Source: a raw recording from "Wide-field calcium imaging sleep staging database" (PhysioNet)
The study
A collection of GCaMP recordings from 12 mice at 16.81 Hz, with each 10 s epoch scored by the authors as wake, NREM sleep, REM sleep or artefact. As its name says, it is a resource for sleep staging from wide-field calcium imaging.

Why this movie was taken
It is one recording of many, not picked for what it shows, so it may be uneventful. This minute of mouse Ms9 was excerpted to hold a change of state if there was one. Scored states: 0-10 s awake, 10-30 s NREM, 30-50 s awake, 50-60 s NREM. One panel shows the whole dorsal cortex, front apparently up. GCaMP reports calcium; single cells are not resolved. Mid-grey is baseline, white +2.5%, black -2.5%; outside the brain is black. Contrast is fixed for this movie but differs between movies. The 504 frames cover 0 to 60 s (about 0.12 s apart), each the mean of 2, enlarged 4-fold. Scale not recorded. The whole-brain mean appears to have been removed, so shared slow waves are hidden and regions can look opposed. No stimulus is mentioned; the exact genotype is not given.

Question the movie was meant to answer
How, if at all, does the spatial pattern of cortical calcium activity differ between epochs scored as awake and as NREM sleep?

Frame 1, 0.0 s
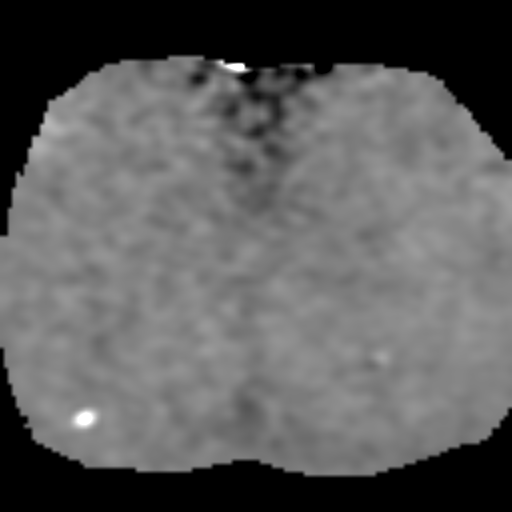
The mouse's dorsal cortex is filmed through the skull region as two hemispheres meeting at the midline: frontal and motor areas toward the nose, somatosensory cortex at mid-level, and retrosplenial and visual areas at the back. GCaMP brightens when calcium enters active cells, so each point pools many cells and neuropil, presumably mostly neuronal. In other work, acetylcholine, noradrenaline and thalamic drive keep awake cortex depolarised, with activity varying by area as the animal moves and senses. In NREM that drive falls, and populations alternate between firing and silence as slow waves. The movie asks whether this changes the spatial pattern; because the shared signal is removed, only differences between regions remain.

The mouse is scored awake here, and most of its cortex sits near baseline, with fine-grained mottling and no sensory, motor or visual area standing out in either hemisphere. This means regions differ little at this instant, not that cortex is silent. The strongest departures are patchy dark spots along the frontal midline and a compact bright dot in one posterior hemisphere. Neither is shaped like a cortical area or mirrored across the midline. The frontal patches probably reflect blood in large midline veins or slight brain motion, and the dot a local optical defect, rather than neuronal firing.

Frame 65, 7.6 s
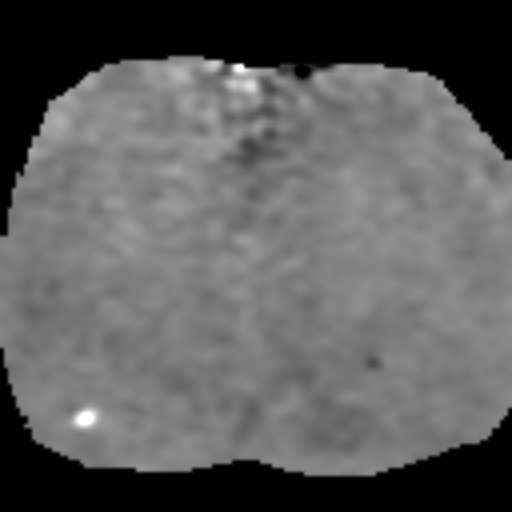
The awake cortex is mostly near-uniform over these seconds, but at 5.5-5.7 s it is interrupted by a brief event that probably reflects a nearly brain-wide rise in calcium. For about 0.3 s the sagittal sinus turns dark along its length, ending in a spot beyond -2% at the back where the venous sinuses probably meet, while probable somatosensory cortex brightens by about 0.4-0.5% in both hemispheres. Vessels that did not follow a shared cortical rise would look dark once the mean is removed. The posterior edge also darkens on both sides, which fits a small body movement with a sensorimotor burst in an awake mouse, although none is seen directly.

Around this, tissue at the posterior midline stays about 1% below the rest from 1.5 s until the event and recovers by about 6.5 s. Posterior cortex on both sides is slightly brighter near 2.4 s as frontal cortex opposite the bright dot dips. Retrosplenial neurons could have fired less, but the shape of the 5.6 s event favours sinus blood.

The frontal midline patches change shape from sample to sample, supporting blood or motion rather than neuronal activity. The posterior bright dot stays put, as a fixed defect would.

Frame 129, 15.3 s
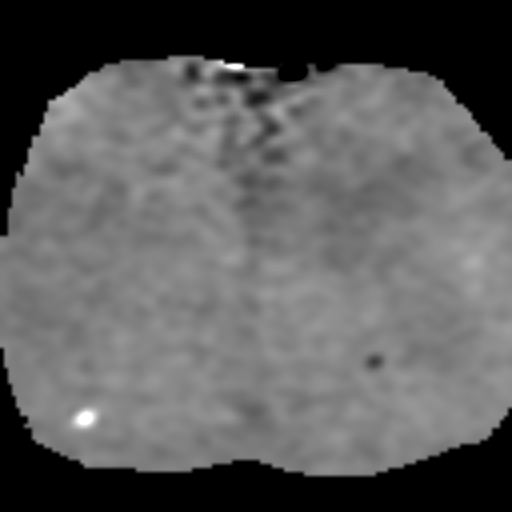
Frontal cortex now rises above the rest again and again, as if its populations were entering shared active periods that posterior areas do not join. From 8.6 to 9.8 s frontal cortex brightens on both sides, by up to 0.8% opposite the fixed bright dot and 0.5% on the dot side, while posterior cortex darkens. After a brief brightening of medial sensorimotor cortex on both sides at 10.1 s, frontal cortex rises again at 11.3-12.2 s. The strongest rise follows a short dip at 12.8 s: at 13.0-14.0 s a frontal-to-lateral band opposite the dot reaches about 1.1%, with only 0.3% across the midline. Medial sensorimotor cortex brightens again on both sides near 14.9 s, and by 15.3 s only weak differences remain.

These areas are too broad for vessels. Each rise builds within a few tenths of a second and lasts about a second, which would suit local active periods of drowsiness or early NREM, although brief waking activity in motor areas would look similar. The first rise precedes the scored onset at 10 s, but a label covering 10 s cannot time falling asleep.

The frontal midline darkens strongly at 10.1 s while sensorimotor cortex on both sides brightens. This favours midline vessels that do not follow a cortical rise, though blood or motion could contribute.

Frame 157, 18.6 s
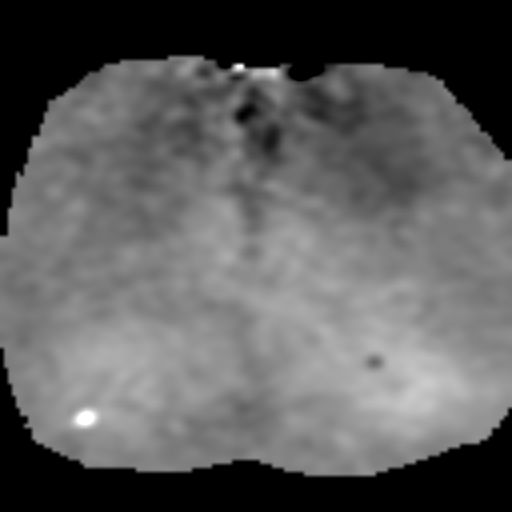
Frontal and posterior cortex swing to opposite sides of the brain mean, the strongest regional split so far and one that fits a NREM slow wave reaching areas at different times. From about 16 s frontal cortex opposite the fixed bright dot fluctuates by a few tenths of a percent within fractions of a second, the start of faster local swings than in the first wake epoch. It then rises to about 0.6% at 17.8-18.0 s. At 18.1-18.4 s a faint dark band forms behind it in medial to mid-level cortex, and at 18.5 s the darkness takes over frontal cortex. By 18.6 s frontal cortex is dark on both sides, about -1% opposite the dot and -0.6% across the midline, while posterior cortex, including probable visual areas, is bright on both.

This reversal within about 0.6 s suits population firing followed by silence better than slower blood-volume changes. Slow waves often travel front to back in other work, but here the dip appears behind the frontal area first, so this wave does not fit a simple front-to-back spread. With the mean removed, frontal neurons may have fallen silent, posterior ones become active, or both.

The frontal midline brightens at 16.3-17.5 s without a matching regional pattern, then darkens, so blood or motion remains likely there.

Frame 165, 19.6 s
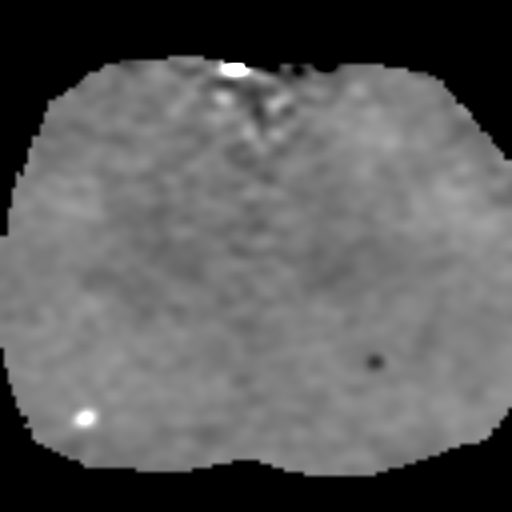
The front-back split collapses within about 0.4 s and then returns more weakly, so frontal and posterior populations come back into step only briefly after the NREM slow wave. Posterior cortex loses most of its relative brightness on both sides between 18.7 and 19.0 s, while a frontolateral patch opposite the fixed bright dot recovers first. Frontal cortex dips again at 19.2 s to about -0.6% on both sides as posterior cortex brightens, giving a split roughly 60% as large as the first. By 19.4 s the dip has largely left the frontal areas, and mid-level cortex, probably somatosensory, is darker in both hemispheres; only a trace remains at 19.6 s.

This second sequence would suit a silent phase spreading backward, but the preceding wave dimmed mid-level cortex first, so no consistent direction is established. The mirrored pattern suggests coordination, probably through the corpus callosum and thalamus.

A dark line runs along the midline at 19.1-19.2 s and then fades. It probably marks the sagittal sinus failing to follow a shared cortical rise that mean removal hides, though blood or motion could contribute.

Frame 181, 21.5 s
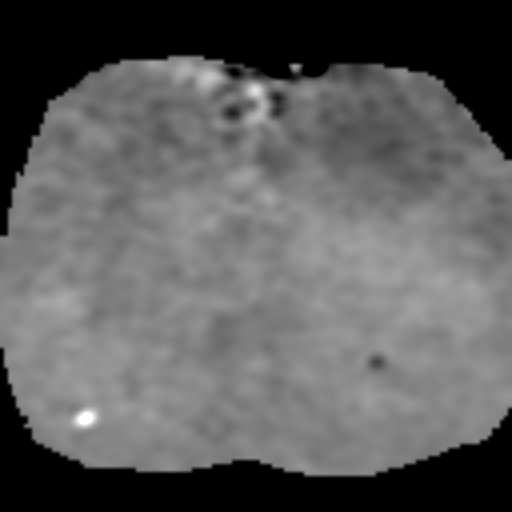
The front and back of the sleeping cortex fall out of step again and again, with frontal dips spaced about 0.6-1 s apart, a rhythm within the 0.5-4 Hz delta band of NREM slow waves (PMC9942432). Frontal and mid-level cortex dips on both sides at 19.8-19.9 s. By 20.2 s a frontolateral patch opposite the fixed bright dot has rebounded, while a darker band lies behind and medial to it. Posterior cortex is then brighter on both sides at 20.5-20.9 s, joined at 20.7-21.1 s by medial sensorimotor cortex as frontolateral cortex darkens. By 21.5 s the frontal dip is strong again opposite the dot and weaker on the other side, with probable somatosensory cortex behind it brighter.

Frontal populations probably pass repeatedly through silent phases that posterior areas do not share at the same instant. The asymmetry is weak evidence for one-sided waves: the two sides largely change together, and in two other recordings of this mouse the same frontal area also swings about twice as much as its partner in both sleep and wake. Uneven optics or a lasting difference in labelling could produce that.

The frontal midline brightens with medial cortex at 20.9-21.1 s, so it does not simply oppose cortical activity; blood or motion remains likely.

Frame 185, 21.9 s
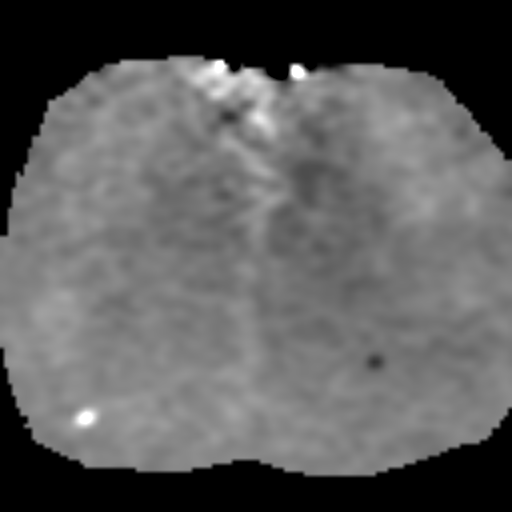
The frontal dip shifts toward medial and mid-level cortex over about 0.4 s, as a silent phase of a NREM slow wave would if it spread backward and inward. At 21.5 s relative darkness is centred in frontolateral cortex opposite the fixed bright dot. By 21.6 s it reaches farther back and medially, with a fainter counterpart across the midline. The contrast weakens at 21.7 s, then by 21.8-21.9 s the dip lies in medial sensorimotor cortex, still stronger opposite the dot, while frontolateral cortex there has become brighter. Frontolateral neurons have probably resumed firing as medial ones quieten. This matches the order at 19.2-19.4 s but not that at 18.1-18.6 s, when mid-level cortex dimmed first, so front-first spread is not a rule here. The weak middle step also leaves separate local dips possible.

At 21.9 s a thin bright line runs along the midline, the reverse of the dark line at 19.1-19.2 s. A sagittal sinus not following a shared cortical fall, hidden by mean removal, would look bright; blood or motion could contribute.

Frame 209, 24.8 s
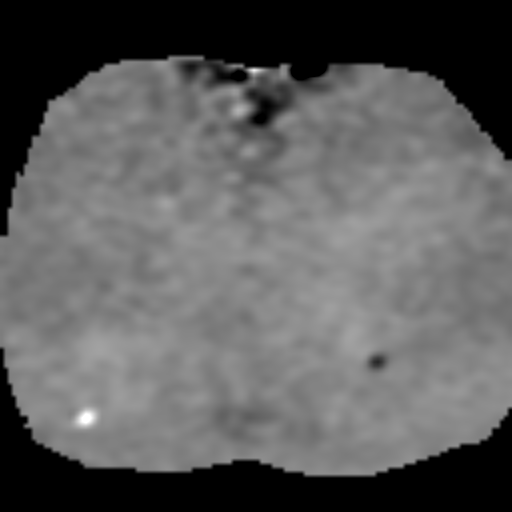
Frontal cortex keeps leaving and rejoining the common rhythm in quick succession, so NREM slow waves continue with only short lulls between them. The medial dip persists to 22.3 s and is gone by 22.4 s, followed by weak frontal darkening at 22.9 s and nearly even cortex at 23.2-23.4 s. From 23.5 s frontal cortex opposite the fixed bright dot drops to about -0.7%, partly recovers, drops again by 24.0 s, rebounds at 24.1 s and drops once more at 24.2 s; the other side dips much less. By 24.3-24.5 s frontal darkness has eased, a smaller dip follows at 24.6 s, and differences are weak at 24.8 s.

Swings this fast suit populations alternating between firing and silence better than changes in blood volume. They remain centred in frontal cortex rather than moving clearly from area to area.

The thin midline line fades along with the medial dip, as expected if the sinus stands out only during a shared cortical change. The frontal midline instead darkens through 24.8 s, again favouring blood or motion. A small posterior midline dip at 24.8 s could be retrosplenial cortex or sinus blood.

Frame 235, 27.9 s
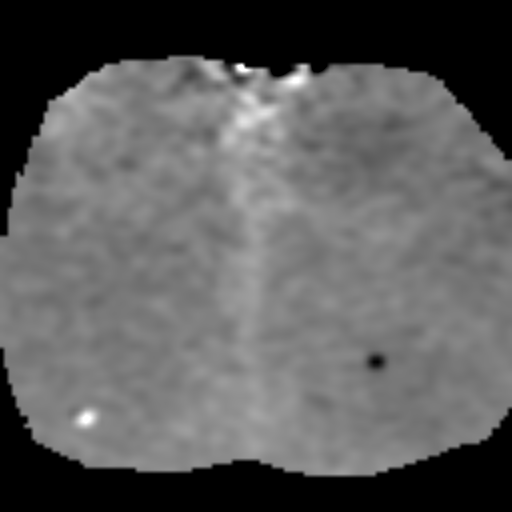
The quick frontal swings of this NREM epoch die down at about 26 s and give way to a steadier, one-sided frontal offset. Until 25.8 s frontal cortex opposite the fixed bright dot still flickers between about -0.2 and -0.6%. From 26 s those rapid changes shrink to the size seen in the first wake epoch, while the same cortex sinks to about -0.6% by 27.1-27.6 s and stays near -0.5% at 27.9 s. Its partner across the midline is only slightly darker, and medial to mid-level cortex behind it, probably somatosensory, is modestly brighter.

An offset lasting more than a second is too long for a single silent phase, so a slower change in excitability or in blood volume is more likely here. The loss of fast swings could mean lighter sleep, or slow waves so widely shared that mean removal hides them.

At 27.9 s a bright line runs along almost the whole midline and merges with the bright frontal midline. The sinus would stand out in this way if the surrounding cortex fell together, but lower blood volume in it, or motion, would look the same.

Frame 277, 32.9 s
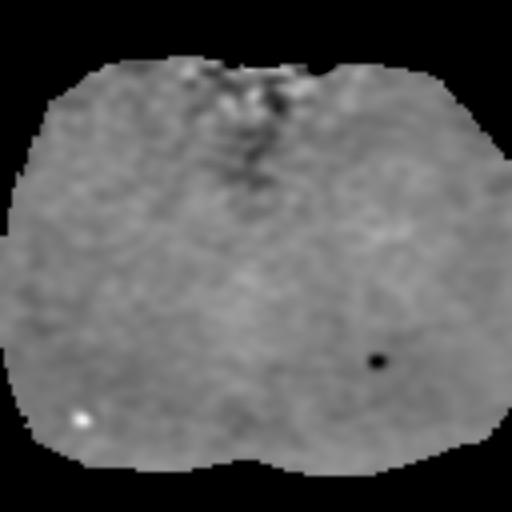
The cortex does not switch pattern at the scored awakening at 30 s: frontal cortex opposite the bright dot stays below the rest from the end of NREM to at least 32.6 s. Its depth drifts, from about -0.8% at 28.6 s, easing near 29.8 s, to about -0.5% at 30.1 s and -0.6% at 32.3 s, but it hardly shows the sub-second swings of 16-26 s. The partner area across the midline stays near baseline, and probable somatosensory cortex behind the offset is brighter, especially on the same side. By 32.9 s the offset is small.

A one-sided offset held for several seconds does not look like repeated silent phases. Slowly changing neuronal excitability or blood volume fits better, so it is poor evidence that local sleep outlasts waking. The fast swings had faded about four seconds before the label changed, but each label covers a whole 10 s epoch and cannot time the awakening.

The bright dot nearly vanishes at 31.0-31.8 s, becoming a dark-bright pair, then returns slightly displaced, while the dark dot across the midline does not move. Something local to that spot probably shifted, rather than the whole brain. The frontal midline turns from bright to dark between 32.1 and 32.9 s, again favouring blood or motion.

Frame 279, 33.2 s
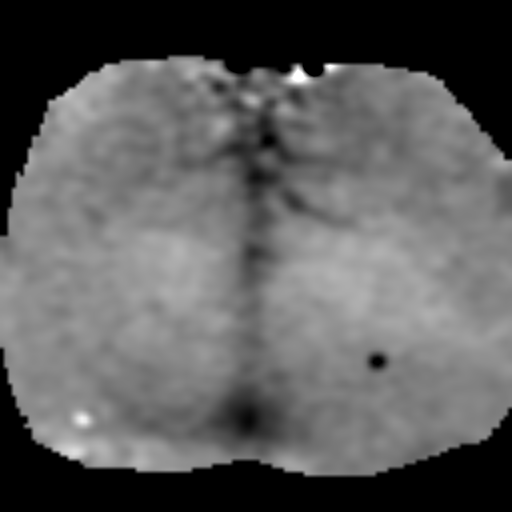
The cortex has probably made a large, nearly brain-wide rise in calcium that mean removal hides, leaving its draining veins as a dark imprint. By 33.0 s the sagittal sinus is dark along most of its length, ending in a spot near -1.9% at the back where the venous sinuses probably meet. By 33.2 s side branches on both sides of the frontal midline are dark too, while probable somatosensory cortex has jumped to about 0.7% above the brain mean in both hemispheres and frontal cortex is relatively dark. The event at 5.6 s, also in a wake epoch, had the same layout. This branching shape favours sinus blood over retrosplenial neurons for the earlier posterior midline dips.

Such a rise could be a burst of arousal or movement, as the awake score would allow, or another slow wave. Within about 0.3 s, it seems too fast for blood flow driven by neuronal activity. In other awake mice, running first lowers haemoglobin in the large midline draining veins (PMC11931294), which should brighten them here, so extra venous blood is a weaker explanation than a shared cortical rise. Brain motion could contribute, mainly at the frontal midline.

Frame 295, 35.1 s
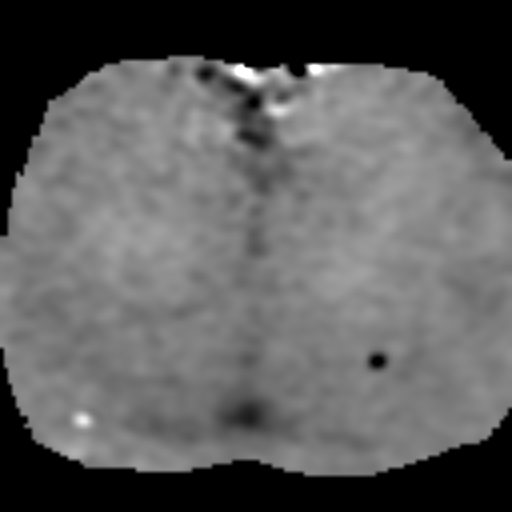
After the burst at 33.2 s the cortex does not fall back to an even state but stays in a new pattern for about two seconds, as sustained waking activity would. Probable somatosensory cortex declines from its peak but remains about 0.3-0.4% above the brain mean on both sides through 35.1 s, after being close to baseline on the bright-dot side before 33 s. The side veins have almost vanished by 33.5 s and the sagittal sinus is much fainter, so the initial burst is brief. Its posterior meeting point then darkens again, from about -1% at 33.7 s to about -1.4% at 34.2-35.1 s.

The persistent somatosensory rise would suit continuing movement or body sensation in an awake mouse, although no movement is visible. The sustained dark veins could reflect raised cortical calcium that mean removal hides. More blood simply from waking is less likely, because total haemoglobin in other mice falls back at the transition from NREM to wake (PMC7758068), though movement could later add blood.

The frontal offset opposite the bright dot lifts by 34.5 s and is replaced by relative brightness of about 0.4% at 35.0 s. This ends the one-sided frontal pattern that began in NREM.

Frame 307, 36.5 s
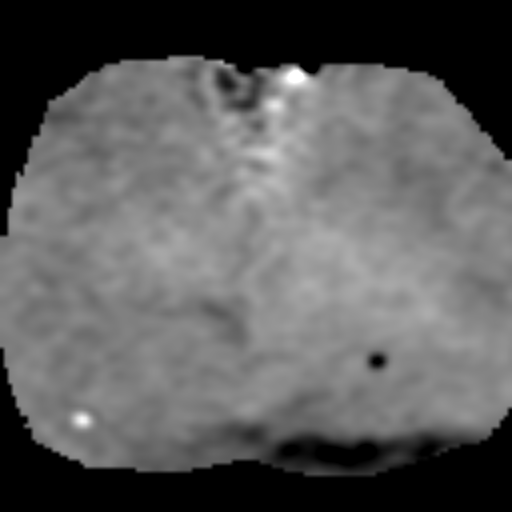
The mouse probably moves at the end of this interval, as an awake animal would, while its somatosensory cortex is still raised. From 35.0 to 36.0 s frontal cortex opposite the bright dot is also bright, peaking near 0.9% at 35.3 s, and at 35.5 s dark side branches briefly join the frontal sagittal sinus. This repeats, more weakly, the venous imprint at 33.2 s, so another shared calcium rise is possible. Probable somatosensory cortex stays about 0.3-0.5% above the brain mean opposite the dot and somewhat less on the dot side.

The sinus then loses its dark imprint abruptly, between 36.1 and 36.3 s, as a dark strip starts along the posterior edge opposite the bright dot. By 36.5 s it is beyond -2.5% in places, while a curved, vessel-like line appears medially in the other hemisphere. Neuronal silence is unlikely in such a sharp, one-sided edge strip. Brain shift, transverse sinus blood or something shading the edge fits better.

Both dots stay put, so if the brain did shift, they would not reveal it; their stability at 33.2 s was weak evidence against motion.

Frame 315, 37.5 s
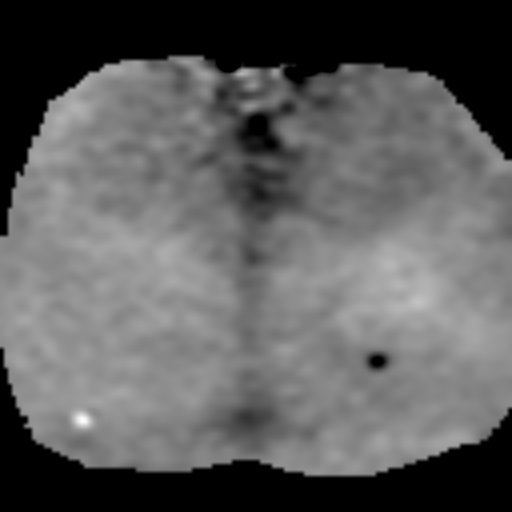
The mouse probably finishes a brief movement while its cortex shows a modest front-back split, despite the awake score. The dark strip along the posterior edge weakens at 36.8 s, strengthens at 37.0 s and is gone by 37.1 s, and a fainter one appears on the other side at 37.2 s. Such abrupt switching argues against transverse sinus blood and favours brain shift or shading, perhaps by an ear.

Frontal cortex, bright a second earlier, meanwhile falls to about -0.5% opposite the bright dot and -0.3% across the midline, as probable somatosensory cortex, raised since 33 s, reaches about 0.5-0.6% on both sides. Movement-related sensory input would do this, but so would a local silent phase like those in NREM, so this pattern alone does not separate the states.

The midline, faintly bright at 37.1 s, is dark along the sagittal sinus at 37.5 s, down to its posterior meeting point. The layout matches the events at 5.6 and 33.2 s. The cortex has probably swung from a shared fall to a shared rise, hidden by mean removal, though brain motion after the movement could contribute.

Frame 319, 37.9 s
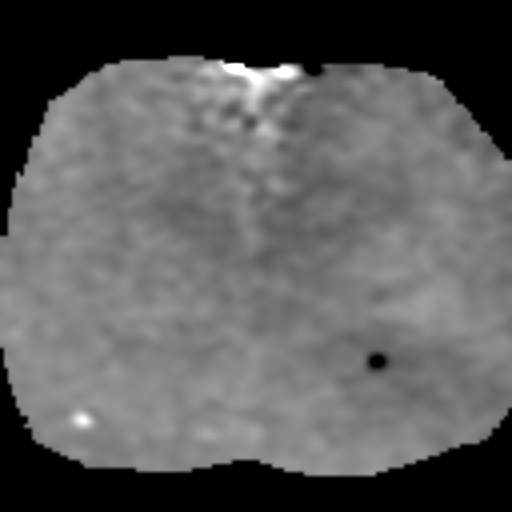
The raised somatosensory activity that began at 33 s ends here, on both sides together, as it would when a movement or a bout of body sensation stops. Probable somatosensory cortex falls from about 0.4% at 37.6 s to the brain mean by 38.0 s. The frontal dip fades over the same interval, and by 37.8-37.9 s medial sensorimotor cortex is relatively dark instead, reaching about -0.4% beside a faintly bright midline. This resembles the front-to-medial order at 21.5-21.9 s, and a local silent phase in drowsy wakefulness could do it, but activity subsiding after the probable movement is simpler.

The sagittal sinus and its posterior meeting point lose almost all their darkness between 37.5 and 37.6 s, while the somatosensory brightness persists slightly longer. GCaMP usually decays more slowly than that, so the shared calcium rise I proposed at 37.5 s now looks less likely than brain motion or another brief change in the veins. The frontal midline edge then flickers to bright, again favouring blood or motion.

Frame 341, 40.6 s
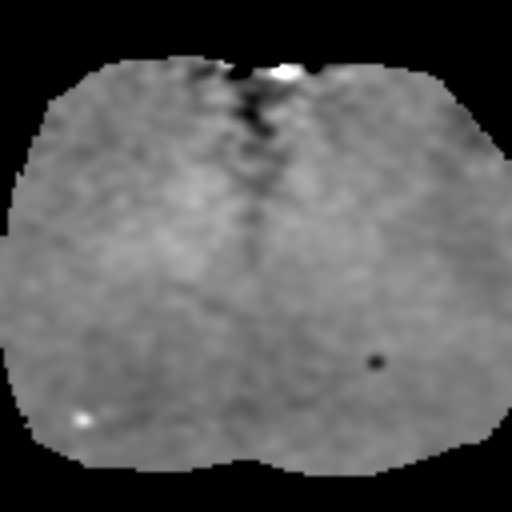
Sensorimotor cortex gradually rises above the brain mean on both sides over about 1.4 s, more slowly than the frontal dips reverse in NREM. The medial dip is nearly gone by 38.4 s and the cortex almost even at 38.8 s. Medial to mid-level cortex, probably motor and somatosensory, then brightens faintly from 39.2 s, more clearly on the bright-dot side at 39.7-40.1 s and more evenly by 40.6 s, while posterior cortex becomes slightly darker. This would suit sustained movement or body sensation in an awake mouse, though no movement is visible, and a slow NREM-like fluctuation remains possible. The lead on the bright-dot side shows that this hemisphere is not simply dimmer everywhere; the larger swings opposite the dot belong mainly to frontal cortex.

The frontal midline turns from bright to dark as the sensorimotor rise builds, and the front half of the sagittal sinus darkens by 40.1 s. At this pace, increased blood volume is plausible, as is a shared calcium rise hidden by mean removal. The dark posterior dot also shrinks and fades without shifting, so it is not a fully stable reference either.

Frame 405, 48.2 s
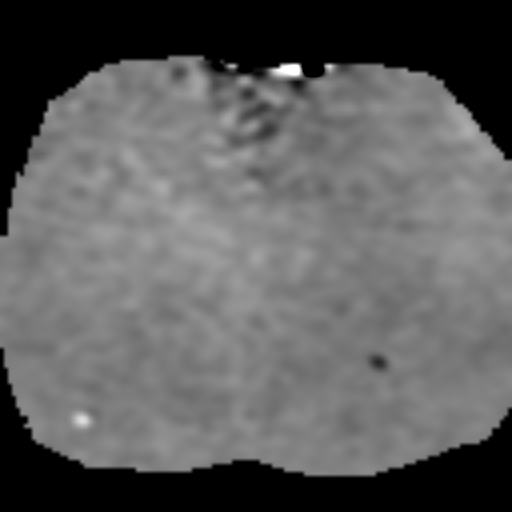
The awake-scored sensorimotor rise ends in a brief shared burst, after which the cortex settles into its most even stretch since the first epoch. Medial sensorimotor cortex stays about 0.4-0.6% above the brain mean on both sides until 41.4 s. At 41.3 s the sagittal sinus darkens along its length, down to about -1.5% at its posterior meeting point, with side branches at the frontal midline. The layout repeats that of 5.6, 33.2 and 37.5 s, and again fits a nearly brain-wide calcium rise that the veins do not follow, probably with movement. By 41.6 s both the veins and the sensorimotor rise are gone, leaving only frontal cortex opposite the bright dot brighter, by about 0.6% at 41.9 s.

From 42.5 s regions differ little. Posterior medial cortex, probably retrosplenial, is slightly darker than lateral cortex at 43.1 s, and sensorimotor cortex on the bright-dot side is faintly brighter near 44.4 and 48.2 s. Frontal cortex shows few of the rapid swings of 16-26 s, which suggests steadier or better-shared firing in quiet wakefulness.

The frontal midline turns bright by 44.4 s and dark again by 45.7 s without a matching cortical pattern, favouring blood or motion. The dark posterior dot vanishes abruptly at 43.9 s and returns by 48.2 s while the bright dot stays, so whole-brain shift alone does not explain it.

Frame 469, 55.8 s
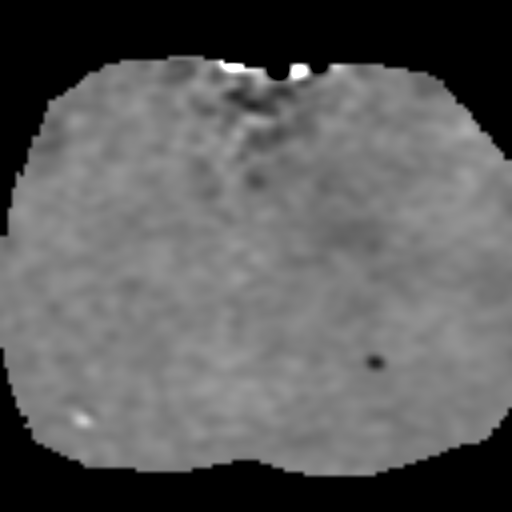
The cortex does not switch into a strong NREM-like pattern at the scored onset at 50 s, but one clear front-back swing breaks an otherwise quiet stretch. At 48.6 s, still scored awake, the posterior edge opposite the bright dot darkens for a single sample, as it did at 36.5 s but more weakly, so a small movement is likely. Frontal cortex is modestly darker at 49.5 s, with lateral cortex opposite the dot brighter. At 51.7 s frontolateral cortex opposite the dot brightens. At 52.3 s frontal cortex dips to about -0.5% there and -0.2% across the midline as posterior cortex rises to about 0.4-0.5% on both sides; it is over within about 0.3 s. A small medial sensorimotor dip at 55.8 s is weaker.

The 52.3 s swing has the shape of the split at 18.6 s at less than half its size, and probably is a weak, isolated slow wave in light sleep. However, the frontal midline and sagittal sinus darken with it, as in the awake events, so a brief arousal or shared calcium rise could do the same. Fast frontal swings are only slightly larger than in wake, so most slow waves here are absent, weak or shared and hidden by mean removal. The frontal midline keeps reversing, again favouring blood or motion.

